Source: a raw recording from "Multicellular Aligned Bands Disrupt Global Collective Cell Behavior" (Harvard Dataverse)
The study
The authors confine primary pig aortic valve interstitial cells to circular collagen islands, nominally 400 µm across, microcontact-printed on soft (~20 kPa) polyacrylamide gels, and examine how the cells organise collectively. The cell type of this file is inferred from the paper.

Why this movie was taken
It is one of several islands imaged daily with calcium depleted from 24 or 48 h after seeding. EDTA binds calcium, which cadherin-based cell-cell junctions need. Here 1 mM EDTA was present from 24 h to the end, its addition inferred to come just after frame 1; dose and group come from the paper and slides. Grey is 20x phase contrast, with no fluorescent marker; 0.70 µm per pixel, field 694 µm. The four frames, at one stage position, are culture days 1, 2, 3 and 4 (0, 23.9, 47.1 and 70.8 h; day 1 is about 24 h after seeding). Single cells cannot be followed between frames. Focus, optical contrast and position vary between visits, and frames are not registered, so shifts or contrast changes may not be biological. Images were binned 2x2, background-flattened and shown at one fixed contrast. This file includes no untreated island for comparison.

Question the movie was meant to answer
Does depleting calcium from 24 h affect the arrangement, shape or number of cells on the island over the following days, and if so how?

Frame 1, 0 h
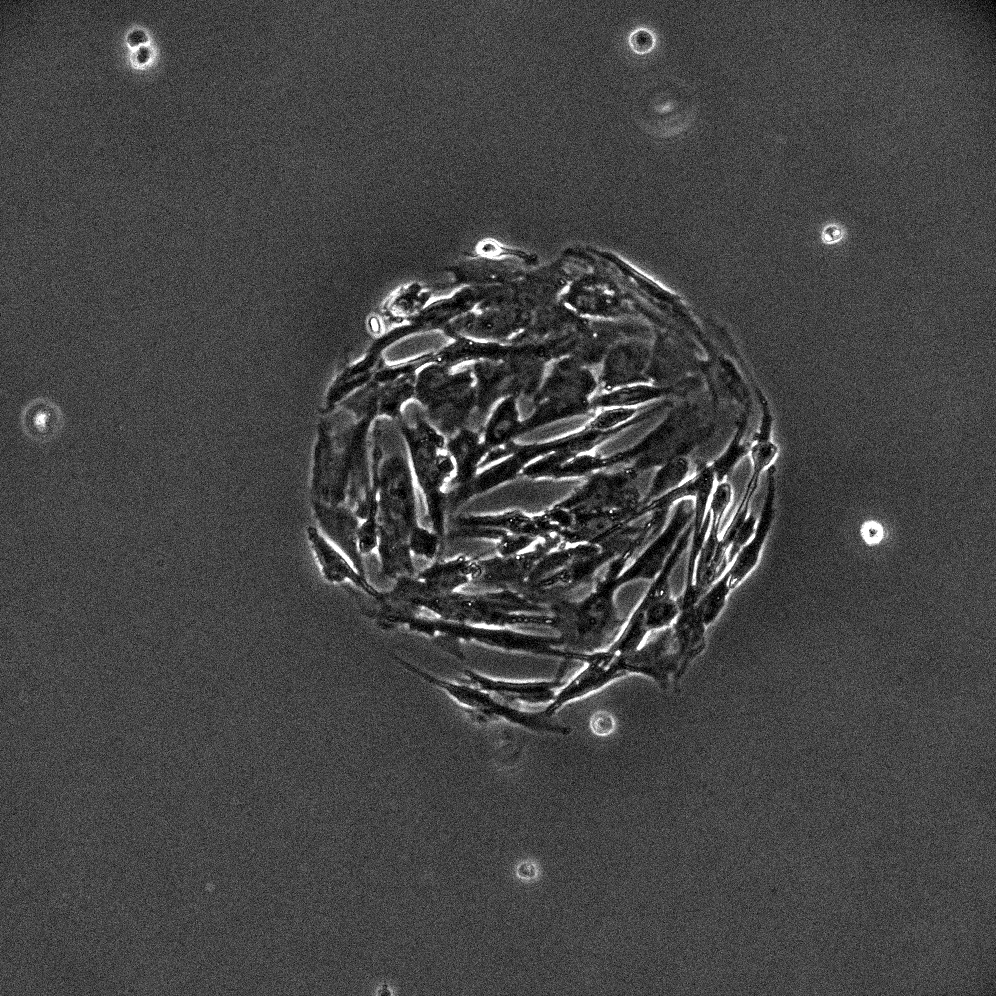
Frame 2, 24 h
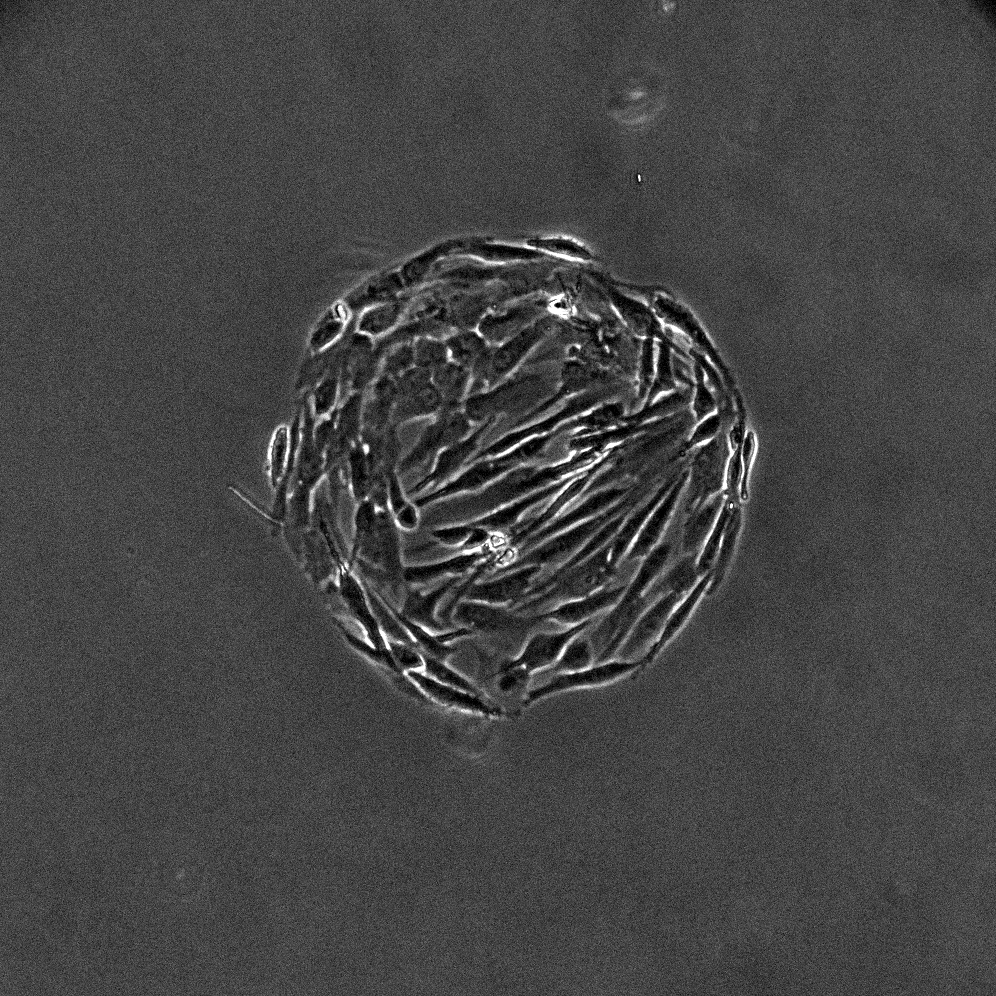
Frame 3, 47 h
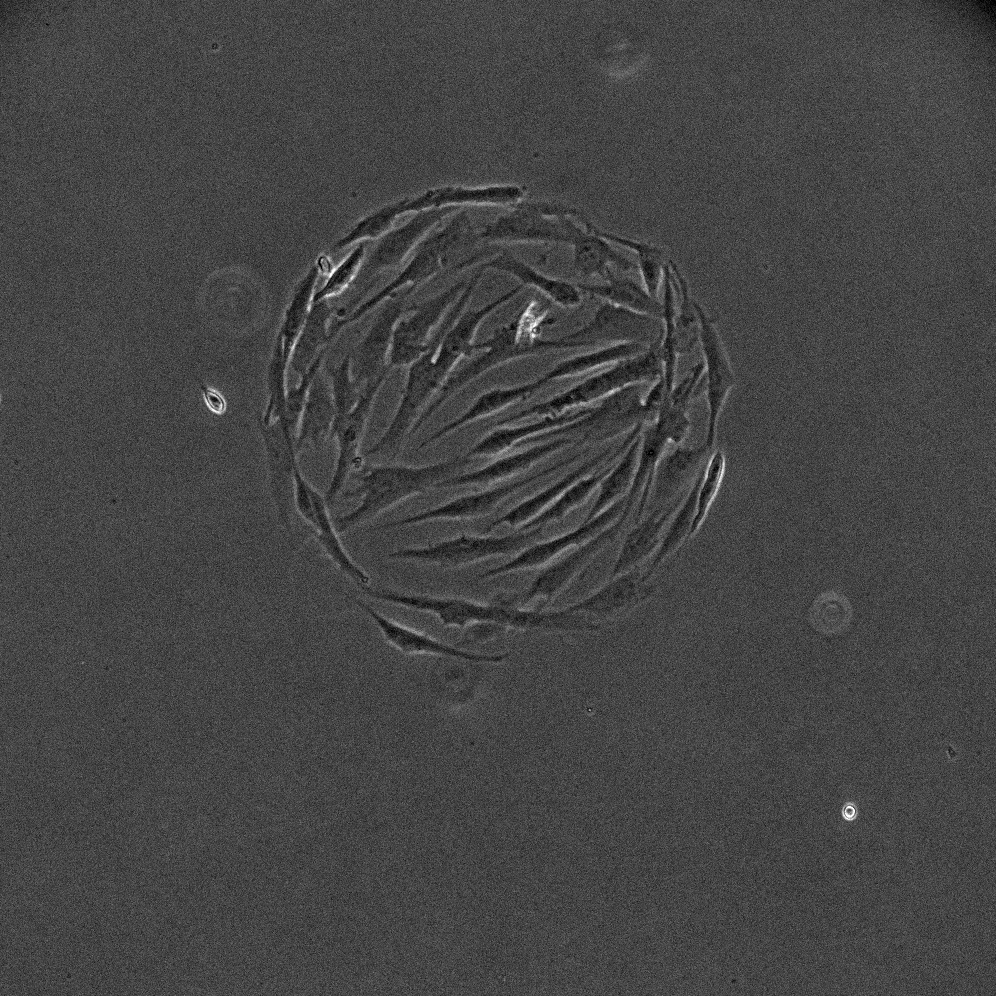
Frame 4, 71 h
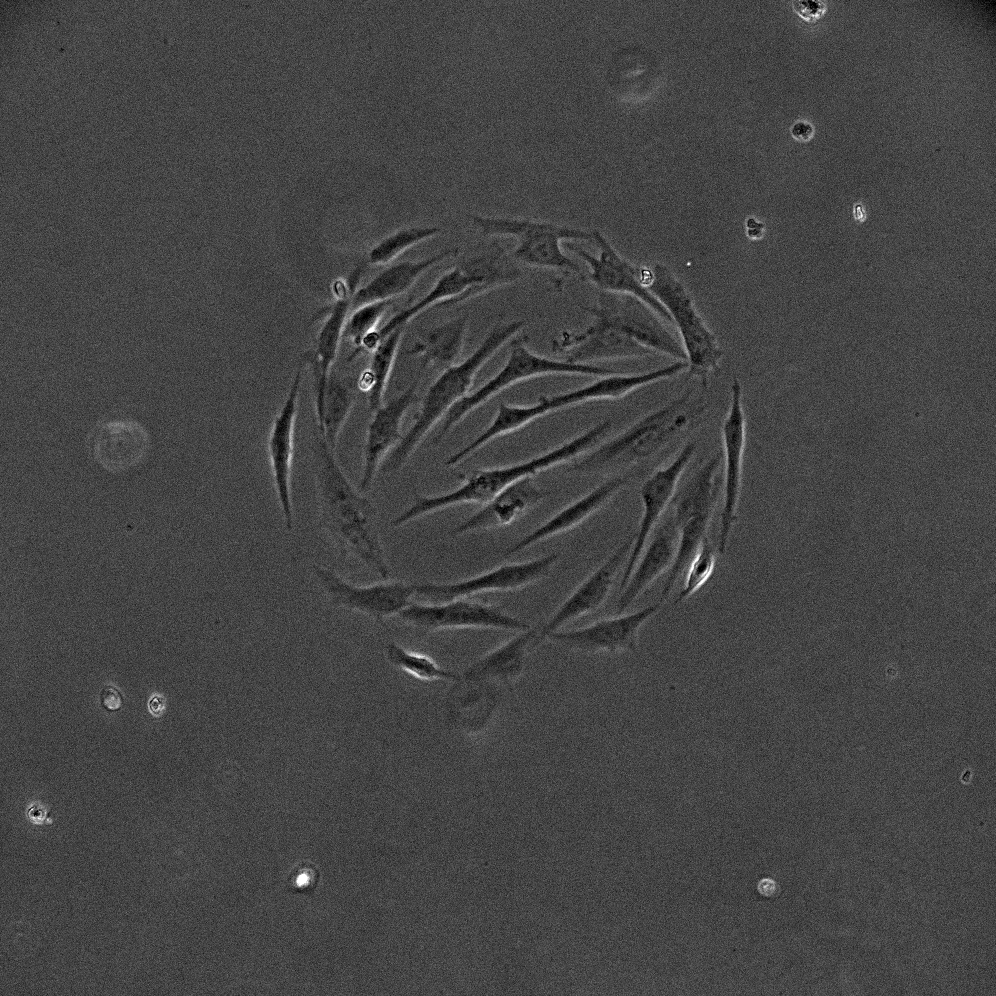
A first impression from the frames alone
The focus of the spindle fan stays pinned to one place on the substrate while the cells around it turn over. The notes say the fan keeps its axis; its origin also seems to stay put. Three features keep the same spacing in all frames: two blurred rings off the island and a small oval body on the upper-left rim. Registered by eye to these, the right-hand meeting point of the spindles lies at about the same substrate position at 24, 47 and 71 h, roughly 20-30 µm inside the rim, and the 0 h spindles already taper toward that area. Cell number changes greatly over this time, so the site outlasts dense packing. Guesses: a local collagen or stiffness irregularity, matrix laid down by the first cells, or an orientation defect held near the boundary because interior and rim axes meet there at a steep angle. A pinned focus suggests a substrate or matrix cause more than a freely moving defect.

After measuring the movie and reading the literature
Cell fan roughly keeps its place while thinning
On one round patch of heart-valve cells, the point toward which a fan of elongated cells converges stayed within roughly 20 to 40 micrometres for three days while the patch thinned out, most simply because the whole pattern kept its direction; why it did so was not tested.

What cannot be tested comes first: collagen and cell-made matrix were not imaged, no untreated island or reseeding was available, and the paper could not be read. Cause, and any role of EDTA, are therefore inference.

Valve interstitial cells line up along the island's edge, while those inside form a slanting fan. The first reader saw the fan's right-hand meeting point stay put. Frames were registered by landmarks and by the island outline, agreeing to about 5 µm, although one ring failed automatic matching.

Three measures disagree on how still it is. A fit of the standard two-defect pattern to the whole island gives a spread of 18 µm over four days, median 19 and 5-95% 16-40 µm over 72 settings. A fit using only nearby cells gives 33-37 µm. A local winding search gives about 65 µm, through one displaced point in a disordered patch at 24 h, which meets the first reader's refutation test. The depth is 40-50 µm, not 20-30. Hence 'partly confirmed': the focus stays in one region, roughly within 20-40 µm, at four daily visits. Daily snapshots may miss excursions. Contrast changes and debris affect the local measures; excerpting to one island selects a good example.

That selection matters. This is the steadiest of 10 foci in 5 islands; the others spread 53-127 µm, including the opposite focus in the same island. Reshuffled daily steps yield so steady a best-of-ten with P=0.09. None of 5 other movies has a focus fixed this well, so a special spot on the substrate is not supported.

What repeats is direction. The interior axis stays within 16 degrees over four days in 5 of 6 islands; the sixth, with a large gap, turns 32 degrees. Yet day-to-day overlap exceeds the best match between different islands in only 8 of 15 intervals, so persistence is clear in axis and weaker in detail.

The best reading is that a kept axis holds the angle of the focus and edge geometry loosely sets its radius. Theory predicts 0.669 R and leaves the angle to the starting pattern (PMC8767198). Median radius is 0.67 R and 19 of 40 positions lie within 0.1 of it, but the range is 0.33-0.99 and evenly spread points would give 27%, so the support is modest.

Aligned matrix made by the cells remains a real rival: in myoblasts it holds defects and rebuilds them after reseeding (PMC13594122), and C2C12 sheets show stationary defects (PMC10019763). It would explain survival after visible thinning. Cells were not counted, and their turnover is not seen. Staining matrix at the focus and reseeding stripped islands would decide.

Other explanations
1. Cell-made aligned matrix holds the pattern (about 25% as main cause). For: survives thinning; known in myoblasts (PMC13594122, PMC10019763). Against: foci in the same conditions spread 56-127 µm (8 of 8 in four other islands). No matrix stain or reseeding exists here, so untested.
2. Local collagen or stiffness flaw at this place (about 5%). For: steadiest of 10 foci. Against: best-of-ten selection gives this with P=0.09; no visible mark. Collagen was not imaged, so untested.
3. Analysis artefact or chance (about 10%). For: local winding moves 65 µm, local fit 33-37 µm, and four daily snapshots can miss excursions. Against: two registrations agree and the same fits show large motion in other islands.
4. A shared stamp or plate direction: several A1/A2 islands have a focus between -25 and +31 deg, noticed after the fact; interior axes differ between islands. Untested.

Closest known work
Nearest: PMC8767198 (opened, passages): theory, reviewing Duclos et al. 2017 (not opened), for spindle cells in discs: two collinear +1/2 defects at 5^(-1/4)=0.669 R, orientation set by the start. Same: geometry. Differs: no registered multi-day positions, confluent cells, no calcium depletion.
PMC13594122 (opened, passages): myoblast defects become stationary as cell-made matrix aligns, and re-form at the same places after reseeding. Same: long-lived position. Differs: unconfined fusing myoblasts, matrix measured.
PMC10019763 (opened, passages): some +1/2 defects in C2C12 sheets stop moving, attributed to secreted matrix, while cells still move. Differs: unconfined, glass, bilayering.
PMC6816557 (search abstract only): model of fibroblast-matrix feedback.
Left as new: only that the axis lasts three days in calcium-depleted, thinning valve-cell islands, with one steady focus.

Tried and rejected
Template matching of the lower ring and the oval at 71 h; replaced by hand-read landmarks checked against outline fits. Winding-number tracking alone, sensitive to disorder, but its result is reported. Line convergence, too coarse. My earlier statement that foci often slide outward: dropped, as only 18 of 30 steps are outward and radial and tangential rms are both 30 µm. B1_ROI7 left out of focus statistics: fit 0.58-0.61 in its last two frames. A shared focus angle between islands: post hoc, not claimed.

